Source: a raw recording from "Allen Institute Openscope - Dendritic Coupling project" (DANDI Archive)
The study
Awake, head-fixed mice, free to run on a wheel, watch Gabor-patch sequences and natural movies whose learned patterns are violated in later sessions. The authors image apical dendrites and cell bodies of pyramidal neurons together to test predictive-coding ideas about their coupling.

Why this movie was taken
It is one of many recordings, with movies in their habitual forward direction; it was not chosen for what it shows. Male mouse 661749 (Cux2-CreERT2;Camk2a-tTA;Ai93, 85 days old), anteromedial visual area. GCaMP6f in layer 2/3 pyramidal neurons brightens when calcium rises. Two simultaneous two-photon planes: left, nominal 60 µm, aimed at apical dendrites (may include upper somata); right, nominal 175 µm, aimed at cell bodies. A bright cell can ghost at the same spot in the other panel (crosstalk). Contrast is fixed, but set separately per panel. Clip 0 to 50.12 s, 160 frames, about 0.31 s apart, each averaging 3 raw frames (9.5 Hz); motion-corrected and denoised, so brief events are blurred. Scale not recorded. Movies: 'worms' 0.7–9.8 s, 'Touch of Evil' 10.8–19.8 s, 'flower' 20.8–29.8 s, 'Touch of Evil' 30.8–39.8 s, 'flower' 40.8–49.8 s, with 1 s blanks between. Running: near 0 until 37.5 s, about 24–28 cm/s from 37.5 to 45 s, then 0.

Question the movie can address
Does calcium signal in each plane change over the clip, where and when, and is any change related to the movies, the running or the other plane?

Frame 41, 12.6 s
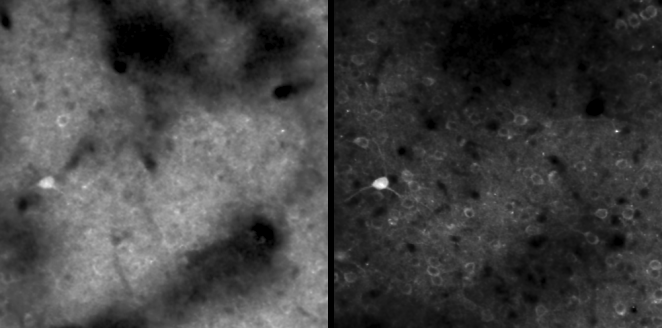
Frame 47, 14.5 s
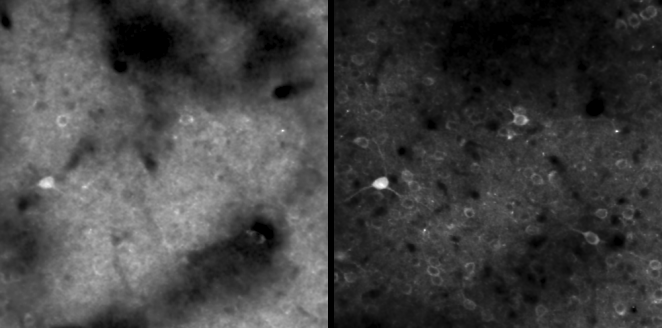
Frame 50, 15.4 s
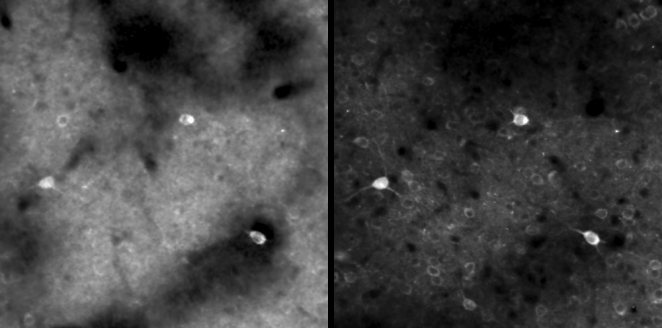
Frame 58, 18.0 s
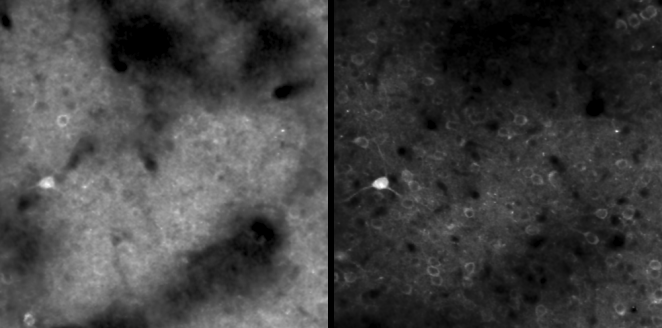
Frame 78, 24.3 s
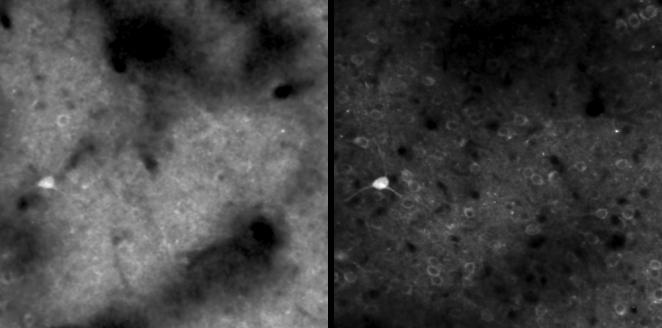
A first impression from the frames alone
One upper neuron fires all three of its bursts about 7.5-8 s after movie onset, in three different movies. This upper layer 2/3 soma peaks at 8.5 s, about 18.3-18.6 s and 48.5-48.9 s. Subtracting movie onsets (0.7, 10.8, 40.8 s) gives about 7.8, 7.5-7.8 and 7.7-8.1 s, in 'worms', 'Touch of Evil' and 'flower'. This corrects Note 19, which said its timing differed between movies. The picture content differs each time, so shared elapsed time fits better than scene tuning. In mice that know fixed-length movies, the cell could signal elapsed time or the approaching end (inference). It is silent near 28.6 and 38.6 s, so it is at best unreliable. A roughly 10 s intrinsic rhythm (slow arousal or vasomotion) would look the same, because trials repeat every 10 s.

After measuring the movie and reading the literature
Late-movie neuron probably marks the gap between movies
One mouse visual-cortex neuron flashed about 7.7 seconds into three of five movies, but it probably responds to the break between movies, because activity in this recording runs about 2.3 seconds ahead of the stated movie times when compared with two later recordings of the same animal.

The timing of this recording could not be checked against raw synchronisation signals, and the cleanest internal test, mid-movie activity alone, was not significant (p 0.16-0.25). The conclusion below is therefore an inference.

The observation is correct for one soma in three of five presentations. A shallow ring-shaped cell brightens at 8.5, 18.3 and 48.5-48.8 s, z 10-22, with no deep counterpart and negligible motion. On the stated clock the peaks fall 7.5-8.0 s into three different movies. It was silent in the repeats of two of those movies. Random timing gives such a cell in about 8% of clips, so this cell alone is weak evidence.

Other cells share the pattern. A few deep somata fire at 8.1-8.3 s in different movies, and another at about 7 s in three trials. Cross-movie phase matches number 26 against 7 expected, 17 of them at 8.0-8.5 s, though these cells are co-active.

Comparison across days argues against elapsed time. Eight days later the deep cell locked at 7 s fires at 9.2-9.4 s, at movie offset, and the 8.2 s group fires 0.4-0.7 s after onset. Over 92 matched deep ROIs, profiles align best at 2.25 s (z 7.3, 0 of 500 shuffles) and not at zero. A third session gives the same lag over 91 ROIs, and the two later sessions agree at zero. Cell by cell, 9 of 18 evaluable ROIs shift by 1.8-2.8 s and 9 do not, so this is a population result carried mainly by boundary activity. Boundary locking across movies reached significance in one of four testable other clips.

Adding the lag puts the target soma's rise at 9.4-10.0 s, in the blank. A soma at the landmark-predicted place in the third session, probably the same cell, peaks at 10.0, 9.45 and 0.16 s uncorrected, only one event being large.

The inter-session lag is seen. Its cause is untested: a clock or excerpting error would produce it, while averaging and denoising could not. Real anticipation at day 85 that later vanished is not excluded (about 10-12%). The lag was measured in deep cells and is assumed to hold for the shallow plane.

Onset and offset transients are known in related OpenScope data and used there to check timing (PMC10192216); gray-period cells are known in V1. No paper for this dandiset was found. What remains is a warning that stimulus-timing claims from this one recording need the raw sync line first.

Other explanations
1. Chance alignment (about 15%). For: P about 0.085 for this clip; silent in 2 of 5 presentations; the same two movies failed on repeat. Against: other cells show cross-movie clustering; probable same cell near the boundary in another session.

2. True elapsed-time or anticipatory signal, timestamps correct (about 12%). For: cross-movie locking is real in this clip; mid-movie shift not significant; 9 of 18 evaluable cells do not shift. Against: the boundary-locked cells move together by about 2.3 s between day 85 and day 93, and days 93 and 116 agree.

3. Intrinsic roughly 10 s rhythm, arousal or vasomotion (about 4%). For: trials repeat every 10 s, and arousal or pupil was not available. Against: the two later sessions agree in phase at zero lag. The ring autocorrelation test failed to run, so this is not formally tested.

4. Similar picture content late in all three films (about 3%). Stimuli not available; would not predict the session shift.

5. Motion, splice or crosstalk (about 1%): checks.

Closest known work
Nearest: PMC10192216 (opened by keyword): OpenScope pyramidal somata and apical dendrites with mean transients at stimulus onset and offset, used to check timing. Same: boundary transients and their use as a timing check. Differs: other stimuli, population means. What is left as new: only a probable 2.3 s offset in this one recording, a data-quality note rather than biology.

PMC10849505 (opened): mouse V1 L2/3; cells active about 300 ms into gray and others ramping before its end, already at baseline. Differs: V1, gratings, 0.8 s gray.

PMC13496207 (opened): VIS/PPC ramping reflects intrinsic relaxation, not prediction. Differs: 0.2 s audiovisual stimuli.

PMC10619982 (opened): movie-fields in visual areas including AM-PM. Differs: content-linked, one movie.

PMC8397750 (opened): episodic V1 movie responses, stable in time, unstable in gain. Differs: one repeated clip.

PMC10860604 (not opened; abstract only): pattern violations in somata and apical dendrites.

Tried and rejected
Motion and duplicate frames: rejected. Deep crosstalk: rejected. Dating running onset from residual motion, to test whether running times are also displaced: uninformative. Ring autocorrelation: script failed, not redone. Whole-frame registration of the left plane to rec_15985294 gave an unreliable shift; seven local landmarks were used instead, six giving about -11 to -15 px in y in the maximum image and one failing there but giving -16 in the median. Positive control: in rec_15985511 two ROIs lock across three 'worms' repeats at 6.5-6.9 s. 'Worms' lag: out of range in a check, not computed in a check. Automatic ROIs include neurites and parts of one cell, so counts are approximate and shuffles treat correlated ROIs as independent, making p values optimistic.
Processing: three-frame averaging (0.31 s) and denoising blur can move an event by a few tenths of a second, not 2.3 s. Excerpting could: a frame-number-to-time mapping error, or frames lost from the denoised file, would produce this offset. Not testable here.

